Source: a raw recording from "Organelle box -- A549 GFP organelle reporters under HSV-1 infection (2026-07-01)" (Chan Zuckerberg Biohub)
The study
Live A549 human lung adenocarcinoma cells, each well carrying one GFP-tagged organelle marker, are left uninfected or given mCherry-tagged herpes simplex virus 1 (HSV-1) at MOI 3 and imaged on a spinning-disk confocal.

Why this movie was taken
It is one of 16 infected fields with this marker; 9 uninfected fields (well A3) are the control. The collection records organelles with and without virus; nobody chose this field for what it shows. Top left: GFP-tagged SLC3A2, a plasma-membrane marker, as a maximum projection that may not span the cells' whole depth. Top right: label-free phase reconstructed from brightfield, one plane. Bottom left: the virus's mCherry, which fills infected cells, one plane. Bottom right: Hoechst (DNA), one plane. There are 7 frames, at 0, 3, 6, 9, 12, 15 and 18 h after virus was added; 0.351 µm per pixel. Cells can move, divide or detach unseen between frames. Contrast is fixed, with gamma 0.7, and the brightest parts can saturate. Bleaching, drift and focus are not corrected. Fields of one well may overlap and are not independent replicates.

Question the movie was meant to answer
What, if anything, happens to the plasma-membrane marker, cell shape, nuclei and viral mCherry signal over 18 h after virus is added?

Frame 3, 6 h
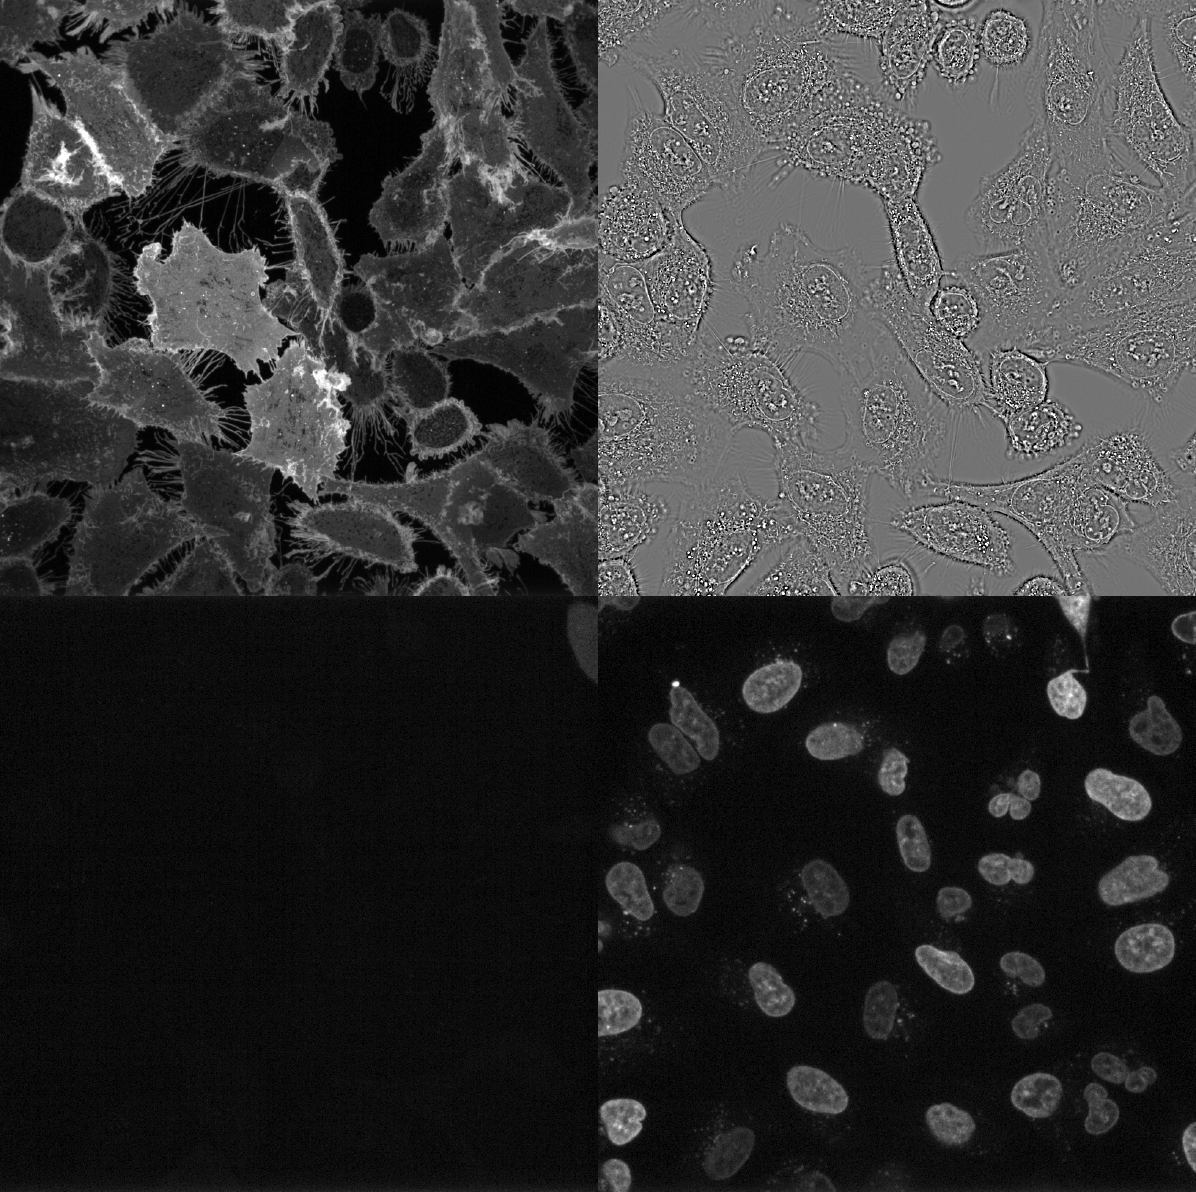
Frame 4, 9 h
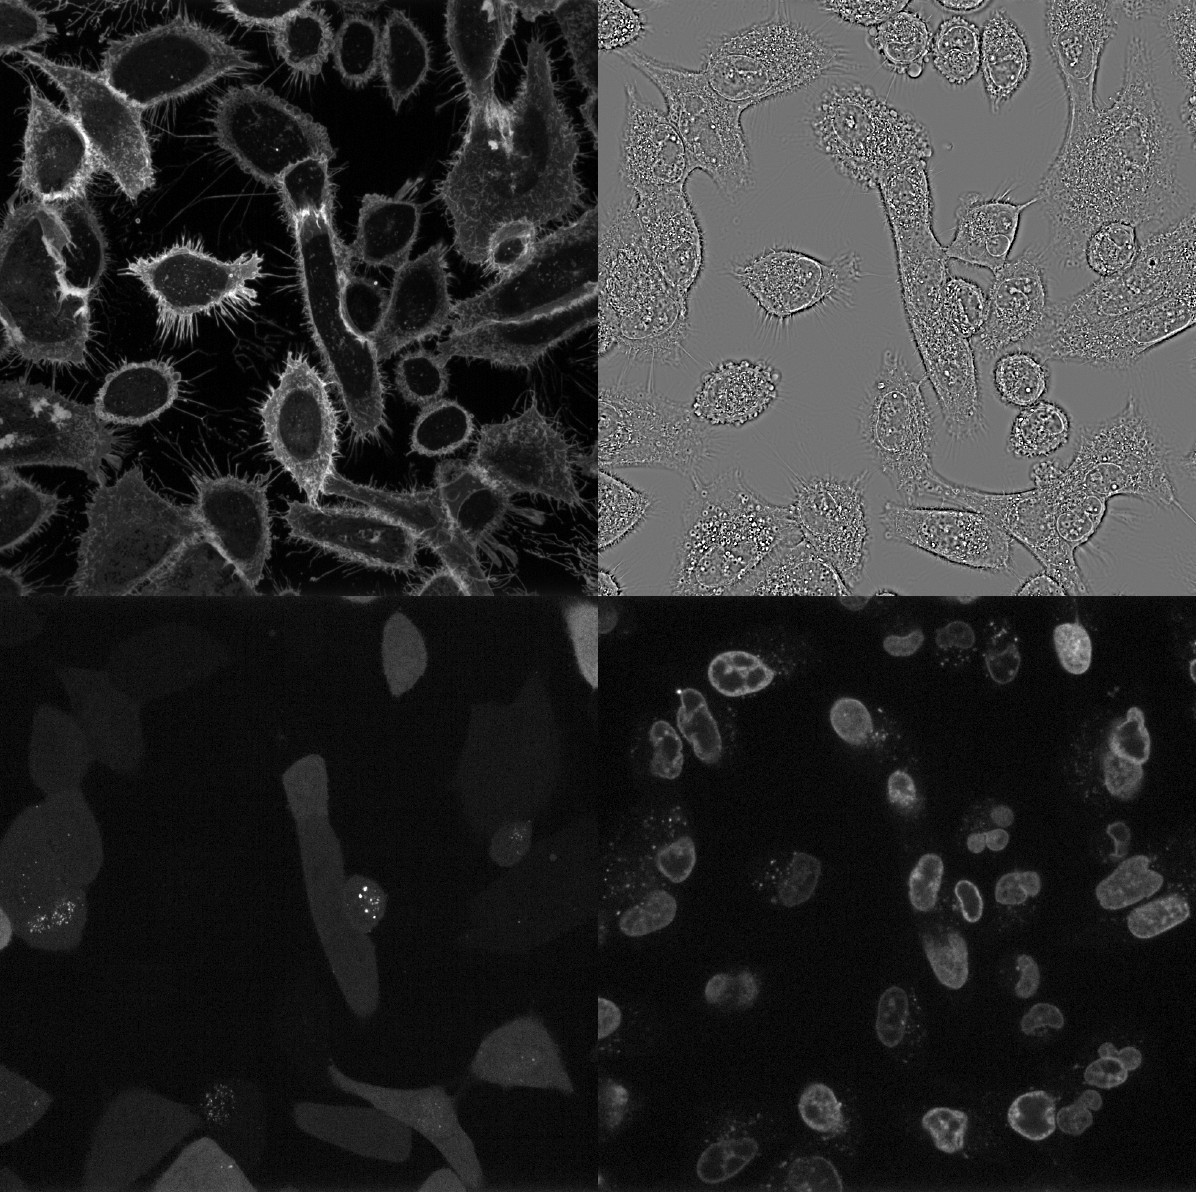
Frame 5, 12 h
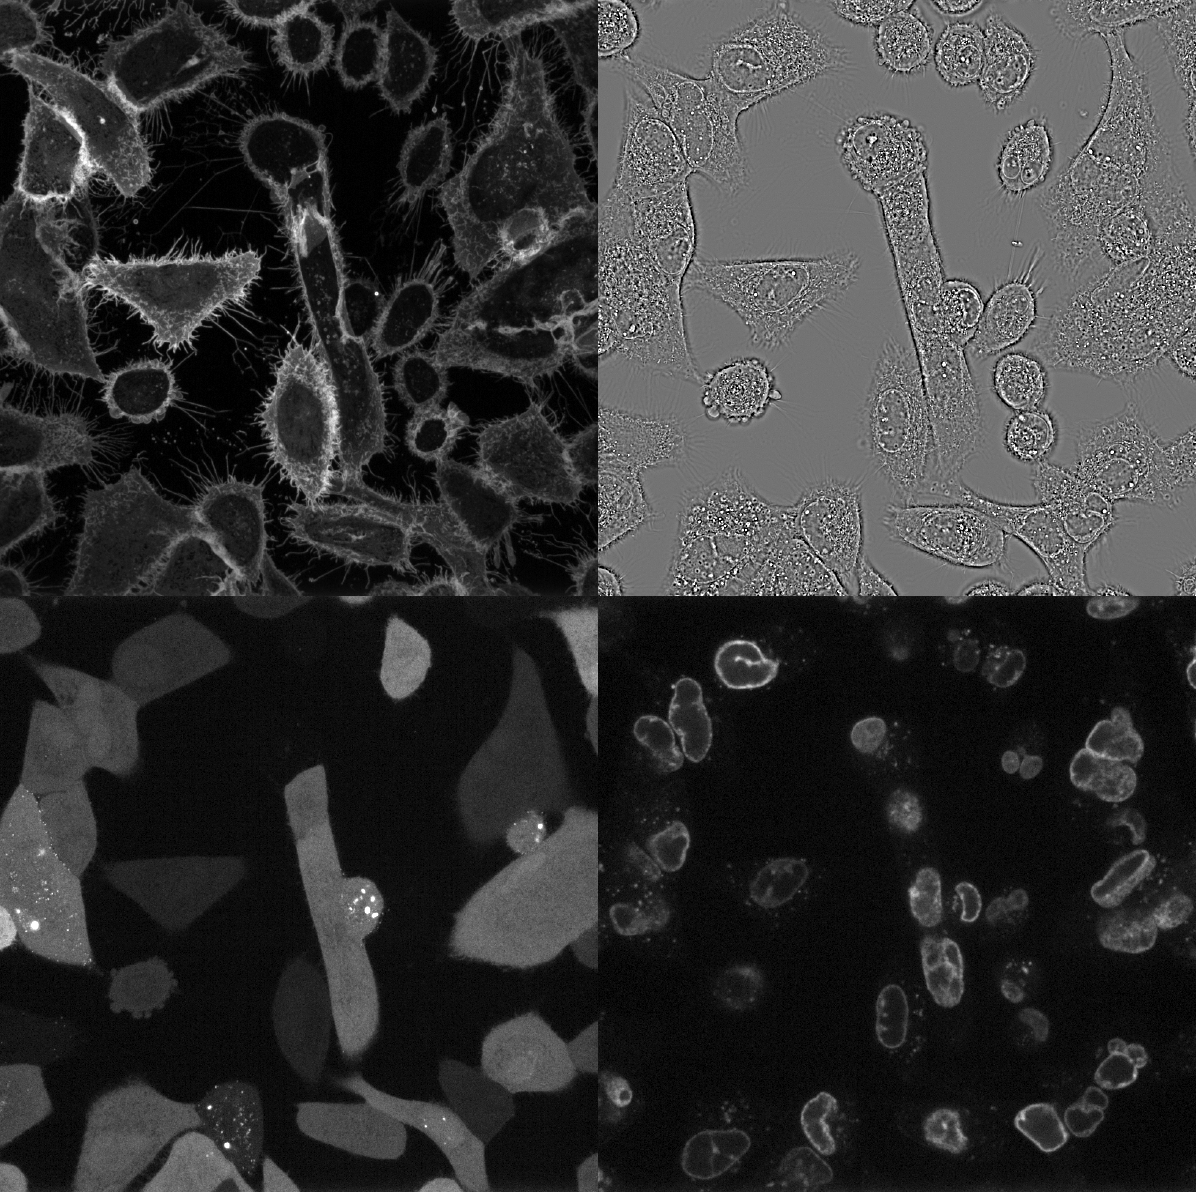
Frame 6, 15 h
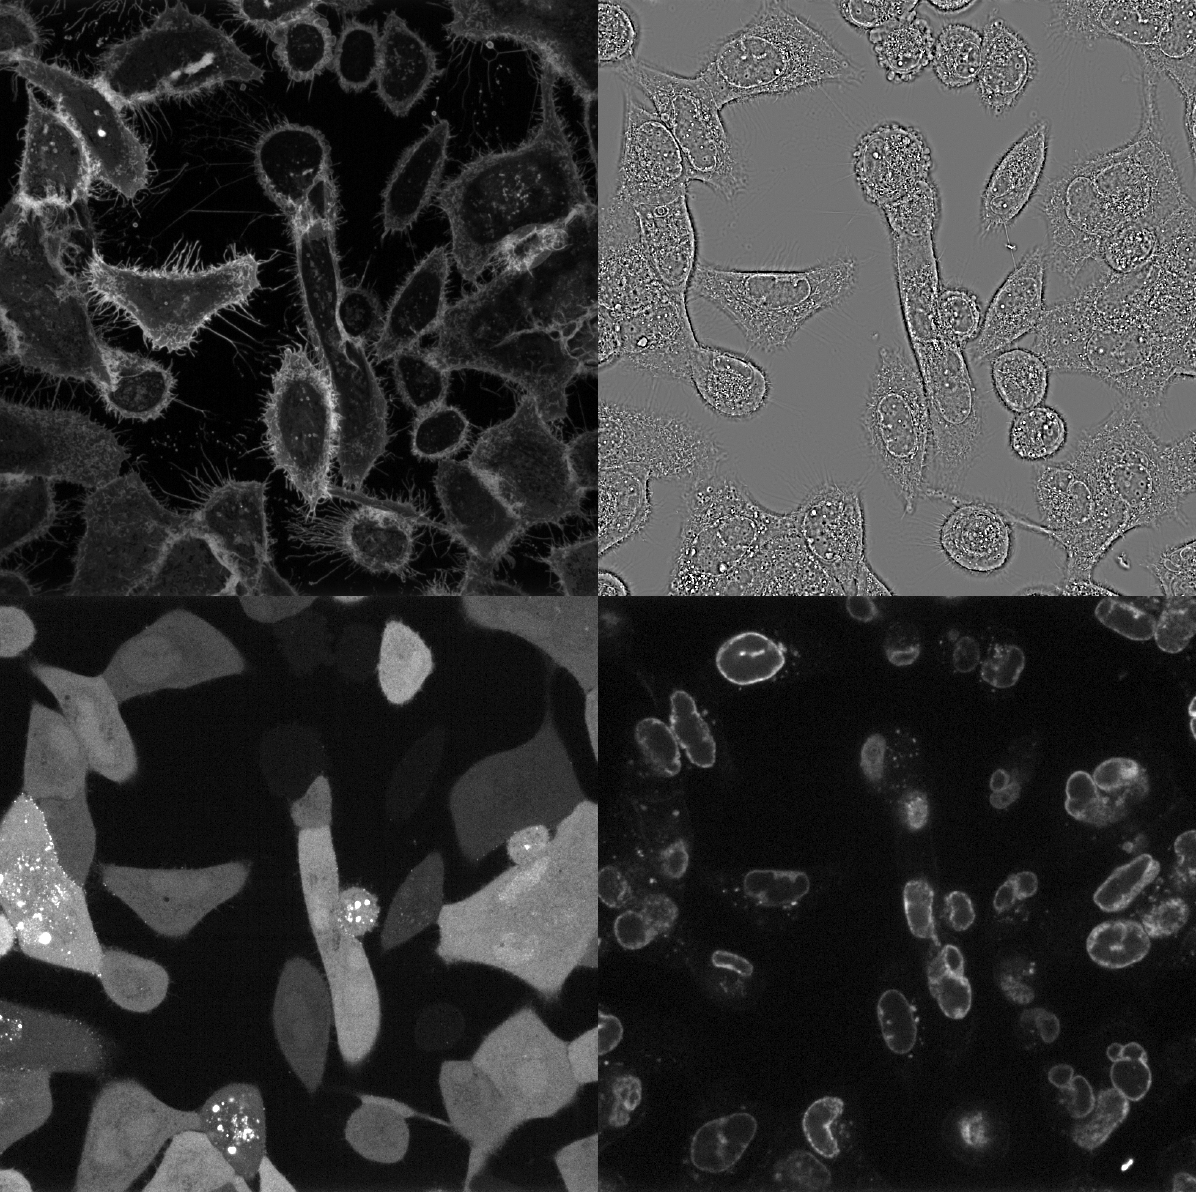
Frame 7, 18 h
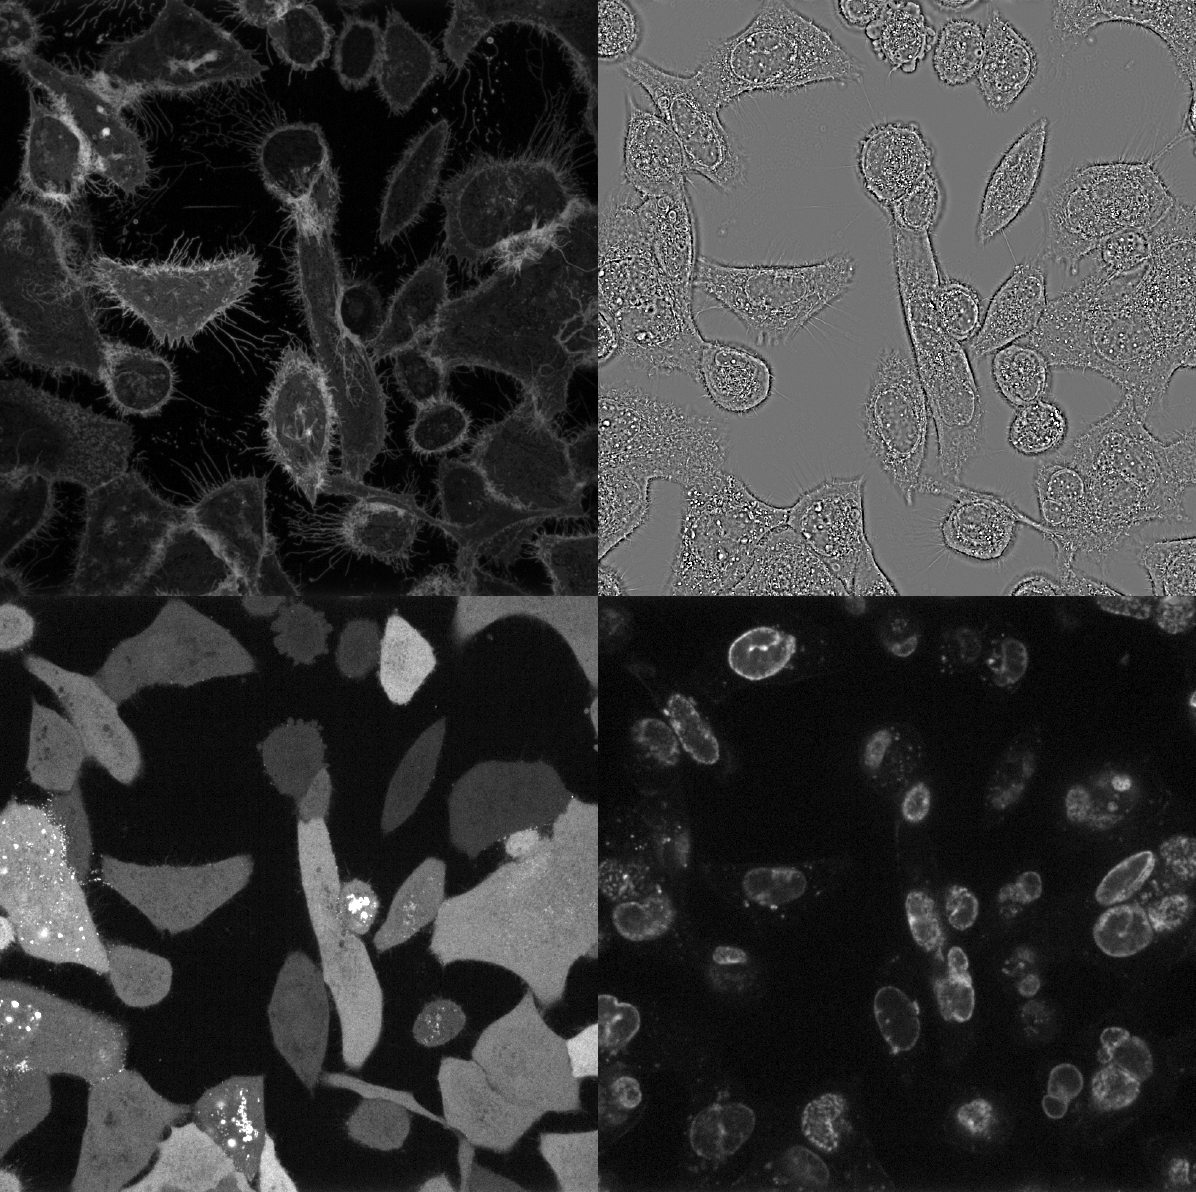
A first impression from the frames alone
A membrane border dissolves in stages between infected neighbours, probably forming a syncytium. Seen: a continuous SLC3A2 border at 9 h becomes segmented at 12 h, a few folds at 15 h and is absent at 18 h, leaving several nuclei in one evenly mCherry-filled area. Known: HSV-1 glycoproteins on cell surfaces can mediate fusion. Inference: fusion pores widen over hours, leaving membrane remnants between them. The cells could instead overlap, or flatten so that the border dims along with the overall fall in SLC3A2.

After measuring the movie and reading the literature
Border between two infected cells breaks up and vanishes
In one pair of herpes-infected lung cells, the membrane line between them broke up and disappeared over about nine hours, leaving several nuclei in one evenly red area, which most likely means the cells fused, although shared contents were not tested directly.

Herpes simplex virus 1 carries membrane-fusing proteins, yet fusion between infected cells is said to be rare in ordinary infection. The claim kept here concerns one pair of cells in this field, with one clear parallel in three other infected fields from the same well.

The decisive tests could not be run. No bleaching, colour mixing, z-stack or fusion-defective virus was available, so shared cytoplasm, fusion pores and the viral cause are untested.

What is seen is solid. The SLC3A2 border separates the two nuclei from 0 h. It stands 7.2 times above its flanks at 9 h, is broken but bright at 12 h, thinner and branched at 15 h, and at texture level at 18 h. It lost about 80% of its peak from 9 to 18 h, against about 30% in the field's bright structures. mCherry matches on the two sides from 9 h, with no dip at the line, through a roughly 23-fold rise.

In B_3_5, mCherry fills one of two cells at 6 h and both evenly at 9 h, with a membrane strip between the nuclei that is shorter but still present at 12 h. One field is suggestive, one shows no clear case. Across fields, nucleus pairs without a border are 43/116 in infected and 11/67 in uninfected fields at 18 h, a supportive but confounded count.

Several measurements go against a confident reading. In this field 8/21 bordered pairs also match in mCherry at 12 h, and a nearby pair with a standing border converges by 18 h. At 9 h an imbalance up to about 15% is not excluded, and at 12 h a small difference is real. Most important, the line overlies a nucleus in 59/90 columns at 12 h and 60/60 at 15 h, so it is then not a full-height wall.

GFP is a maximum projection, and mCherry and DNA are single planes. A projection could turn a sloping overlap into a line and its later flattening into a loss; the excerpt at 3 h steps could hide a fast event. It does not easily explain the even mCherry or the near-complete loss, but only the archive's 3D stacks can settle it. I therefore put fusion at about 80% and overlap at about 14%.

Whether contents mix before the border clears, or a fold is left after quick fusion, is not resolved. The record reports nothing on fusion. The nearest opened paper, PMC5962101, shows fixed, drug-induced HSV-1 syncytia; slow pore widening is discussed for other fusogens. What is left as new is a live sequence of one border's loss in A549 cells: a new case of a known kind.

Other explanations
(1) Overlap or flattening, with similar mCherry by chance, about 14%. For: GFP is a projection; the line overlies the lower nucleus in 59/90 columns at 12 h and 60/60 at 15 h; 8/21 bordered pairs in this field match at 12 h; a nearby pair with a standing border converges from log2 1.62 to 0.34 to 0.12. Against: the peak falls about 80% against about 30% in bright structures of the field, the match lasts 9-18 h through a roughly 23-fold rise, and no free edge of an overlapping cell is seen at 18 h.
(2) Sister cells joined by a bridge, or one binucleate cell with a fold, about 4%. For: divisions between frames are unseen. Against: border and well-separated nuclei from 0 h.
(3) Focus, drift or bleaching, about 2%. Against: sharp filopodia and other borders in the same frames; shifts up to 6 px.
(4) Within fusion: pores first with slow border removal, or rapid fusion with a leftover membrane fold. Not separated: the broken line at 12 h, lying over a nucleus, fits a leftover fold as well as a standing border.

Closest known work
Nearest, PMC5962101 (passages opened): HSV-1 syncytia in Vero cells, fixed at 12-18 h with ZO-1 and DNA stains; says cell fusion rarely occurs in HSV-1 infections, and that salubrinal-induced fusion rises with MOI. Same: virus, time window, several nuclei inside one border. Different: fixed, Vero, drug-induced, no order of events. What is left as new is only a live view, at 3 h steps, of one border's loss with membrane and cytoplasmic labels in A549.
PMC2646142 (passages opened): reovirus FAST proteins; discusses fast microfusion then slow pore widening in worms and yeast, with vesiculation as one proposal. Same: the staged idea. Different: other fusogens.
PMC13556964 (passages opened): review of syncytium-forming HSV-1 and gB fusion stages.
PMC10892784 (passages opened): hyperfusogenic strain ANG, reporter assay.
PMC8537622 (passages opened): betaherpesvirus fusion review.

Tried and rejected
Late mCherry equality as proof of fusion: rejected (control pair reaches log2 0.12 at 18 h with its border standing). Columns above 2x flank as a border test: rejected, null lines pass too often. First draft's title that contents are shared before the border goes: withdrawn, as the 12-15 h line overlies a nucleus. B_3_5 strip 'nearly gone' at 12 h: corrected. B_3_3 pair at x 150-320, y 150-180: not counted, an mCherry step remains. B_3_5 late-converging pair near (450,250) and (440,330), y,x: not counted, contact brightly marked. Upper group in the main field (x 500-560, y 100-250): possible, not measured. Automatic ridge survey and nucleus-pair survey: rough base rates only. Global-threshold Hoechst segmentation merged nuclei from 9 h.

